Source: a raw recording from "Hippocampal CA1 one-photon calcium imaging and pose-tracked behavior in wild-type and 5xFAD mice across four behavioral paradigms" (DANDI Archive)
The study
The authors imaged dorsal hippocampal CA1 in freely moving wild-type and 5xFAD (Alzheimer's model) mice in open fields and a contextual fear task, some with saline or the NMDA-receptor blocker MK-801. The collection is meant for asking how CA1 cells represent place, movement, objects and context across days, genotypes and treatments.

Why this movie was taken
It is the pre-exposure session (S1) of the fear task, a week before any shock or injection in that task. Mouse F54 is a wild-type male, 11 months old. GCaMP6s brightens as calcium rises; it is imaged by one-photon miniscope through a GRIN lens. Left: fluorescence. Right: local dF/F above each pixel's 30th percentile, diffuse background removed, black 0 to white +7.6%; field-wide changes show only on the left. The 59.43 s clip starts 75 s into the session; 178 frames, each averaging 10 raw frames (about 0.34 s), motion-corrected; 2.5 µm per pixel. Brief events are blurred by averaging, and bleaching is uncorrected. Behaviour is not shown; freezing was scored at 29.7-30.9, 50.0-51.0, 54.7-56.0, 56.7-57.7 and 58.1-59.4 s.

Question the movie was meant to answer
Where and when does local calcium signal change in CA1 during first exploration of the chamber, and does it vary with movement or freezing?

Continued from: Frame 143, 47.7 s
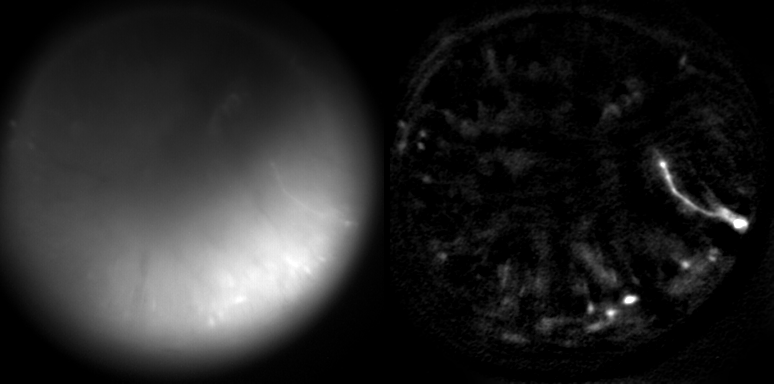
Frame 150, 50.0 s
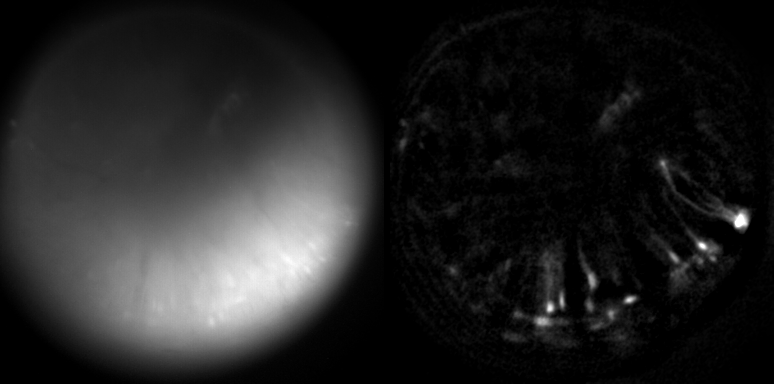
CA1 launches another staggered recruitment just before the second scored freeze, so this pause, unlike the first, is not preceded by a broad lull: body motion eases (index 353 to 210 at 48-50 s), but whole-field fluorescence stays high until about 49.7 s. A lower-right haze at 48.0-48.3 s gives way by 49.0 s to a band ending at a small probable soma. By 49.4 s a neighbouring soma fills a thin process about 200 µm long, while at the bottom two adjacent cells and a third with about 150 µm of process are bright. Movement or place input could recruit them, but position is unknown; rim ripples suggest residual motion, so the haze is less certain.

The right-flank soma stays intense while its main process fades from 49.0 s, repeating the earlier pattern. Thinner processes now fan out beside it as a second soma about 25 µm away starts to rise, so some probably belong to that neighbour. Several processes converge near the bright inner end, making overlap a likelier explanation than a purely local spike.

Most of the new dendrites are already dimming at 50.0 s, just as freezing begins, too early to attribute this to immobility.

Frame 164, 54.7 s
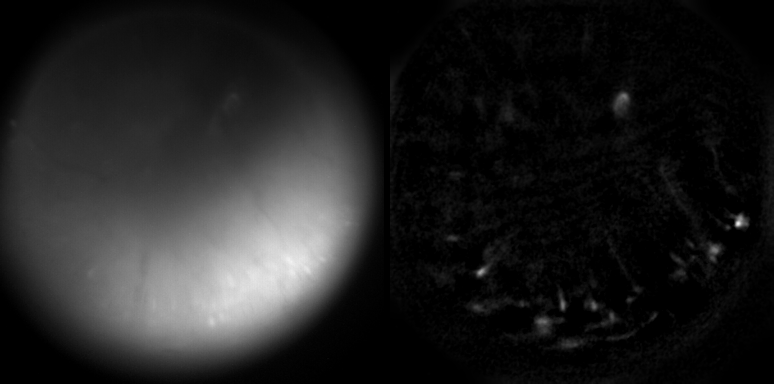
CA1 activity falls across the whole field during the second scored freeze (50.0-51.0 s), although some cells fire through it. Raw fluorescence drops by about 13% between 49.4 and 51.0 s, mostly after freezing begins, and the active share of the cell band halves. Withdrawal of movement-related drive from cells and neuropil would do this, though focus, illumination or blood flow could contribute. Against the trend, a lower-arc cell already active at 50.0 s becomes intense by 50.7 s, filling about 170 µm of apparent apical dendrite. On the right flank, the soma about 25 µm from the long-active one flares at 50.4 s with paired strands like those of the 3.4-8 s cell, probably the same cell firing again. Brief immobility does not silence CA1; immobility-related or local place input could drive these cells.

After the freeze, recruitment moves on as the motion index recovers from 83 to 222. A bottom cell with its broad dendritic band and a lower-right neighbour brighten by 51.7 s, a lower-left group by 52.4 s, and a lower-right cell with a curved right-flank process by 53.1 s. Most dendrites then fade before freezing resumes at 54.7 s, as around the first bout. The first right-flank soma has stayed raised for over 7 s, suggesting repeated firing.

A thin process running along the outer side of the cell band is clear by 54.1 s. An interneuron or basal dendrite is possible, as is a vessel edge with motion. The soma-less signal returns as a compact oval beside the fixed raw structure.

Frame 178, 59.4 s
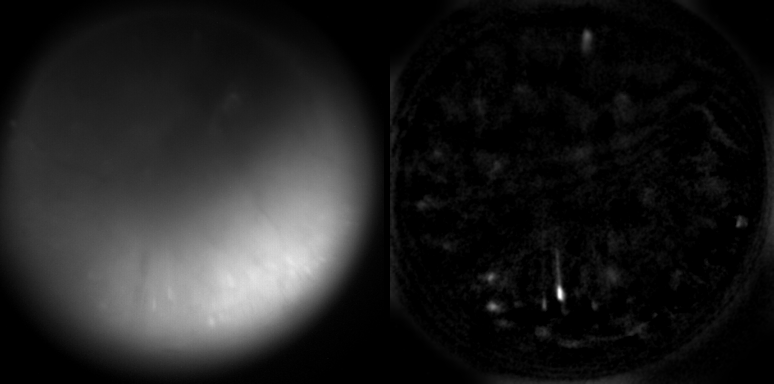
CA1 narrows to a few active cells across three scored freezes (54.7-56.0, 56.7-57.7 and 58.1-59.4 s), but one bottom cell responds strongly. Most lower-arc signals sink by 55.4 s, continuing a decline that began before freezing, and body motion is the lowest since 4-6 s (index 116, 73, then 44). Whole-field fluorescence falls to its lowest level in the clip by 59.1 s, so drive to neuropil probably falls too, though bleaching may add slightly. By 56.4 s, between bouts, the bottom cell has filled its soma and about 190 µm of apparent apical dendrite. It is brighter at 57.1 s, within the second bout, then its dendrite fades before its soma. In the last frame, as the third bout reaches the end of the clip, both rebrighten, so it probably fired a second burst. A signal extending outward from its soma at 57.1-57.8 s could be basal dendrite or an overlapping neighbour.

The right-flank soma brightens again at 56.4-57.1 s and then decays, while lower-left somata appear from 57.8 s. Local place or immobility-related input could sustain these cells. Five brief bouts, three of them clustered here, and earlier lulls without freezing leave a specific freezing effect unproven.

The oval fades as another inward, soma-less signal persists, suggesting separate sources. The outer process changes little through repeated motion ripples, which favours a vessel edge over a firing interneuron.

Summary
CA1 pyramidal cells fire when CA3, entorhinal and local inputs excite them; spikes admit calcium, and GCaMP6s reports it with a slow decay. Here, small sets of cells along a curved, probably edge-on cell layer took turns, often with inward processes, probably apical dendrites (0.0, 15.4 s). The active set was largest at 0-2 s and broadened again at 11.4-15.4, 20.5-24.5, 32-35 and 42-50 s. Onsets were mostly staggered over a second or more, but separate cells sometimes rose in one frame (33.9, 45.7 s). Activity thinned around 9.7, 28.9-31.2, 40.0 and 54.7-59.4 s. Several cells rebrightened, including a bottom cell at 56.4 and 59.4 s, which probably means repeated bursts. Raw fluorescence also rose and fell across the whole field by up to about 10% either side of its mean: up about 8% at 19.8-21.5 s, highest at 46.7 s, down about 13% at 49.4-51.0 s. This could be neuropil activity, with focus, illumination or blood flow possibly contributing. The relay resembles sparse place coding in other studies, but position is unknown here.

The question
Mostly answered for this clip. Where and when: local calcium changes lie mainly along the lower and flanking cell band and its inward processes, with membership changing within seconds (compare 0.0, 15.4, 33.6 and 45.3 s). Movement: across thirty 2 s bins, the active area and raw field brightness both rose with the recorded body-motion index (rank correlations about 0.5 and 0.66; none of 29 time-shifted comparisons matched them), together with it or up to 2 s later. The link is not general: among other wild-type mice in this task, one showed it (0.5-0.6), one weakly (0.3-0.4) and one the reverse (-0.25 to -0.7). Freezing: the active area was about a third of its level elsewhere, and it fell further within the first two bouts. But declines usually began earlier, a similar lull near 40 s had low movement without freezing, and three of five bouts fall at the end. Low movement explains this as well as freezing does. Cells still brightened in bouts (50.4, 50.7, 57.1 s), so immobility does not silence CA1.

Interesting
1. Apparent dendrites lost signal before their somata (49.0-50.0 s; after 57.1 s a dendrite fell to about a third in 1 s while its soma kept three quarters). Faster dendritic clearance or continued somatic firing could explain this. I am confident of the pattern, less of the cause; some brighter somata reach the display ceiling, which exaggerates it. Two-photon imaging with electrical recording would test it.

2. One sharp-edged, soma-less patch about 90 µm across, inward of the cells, flashed repeatedly with the same outline (8.7, 11.1, 22.8, 25.9, 40.0 s). It rose within a frame or two and faded in about a second. Raw fluorescence there jumped about 20% at 25.9 s with little change around it, so a resident source is likelier than motion. In mouse cortex, astrocyte calcium lagged running by seconds [PMC10278990], which fits poorly, but glia stay possible because the CAG promoter is not neuron-specific. Cell-type-restricted GCaMP and histology would identify it.

3. Whole-field brightness followed body motion more closely than the active area did. Movement may drive neuropil broadly while place selects cells; CA1 speed cells of both signs are known, at about 9% of cells [PMC9249394]. Confidence is low. A calcium-independent fluorophore, with tracked position and speed over many pauses, would test it.

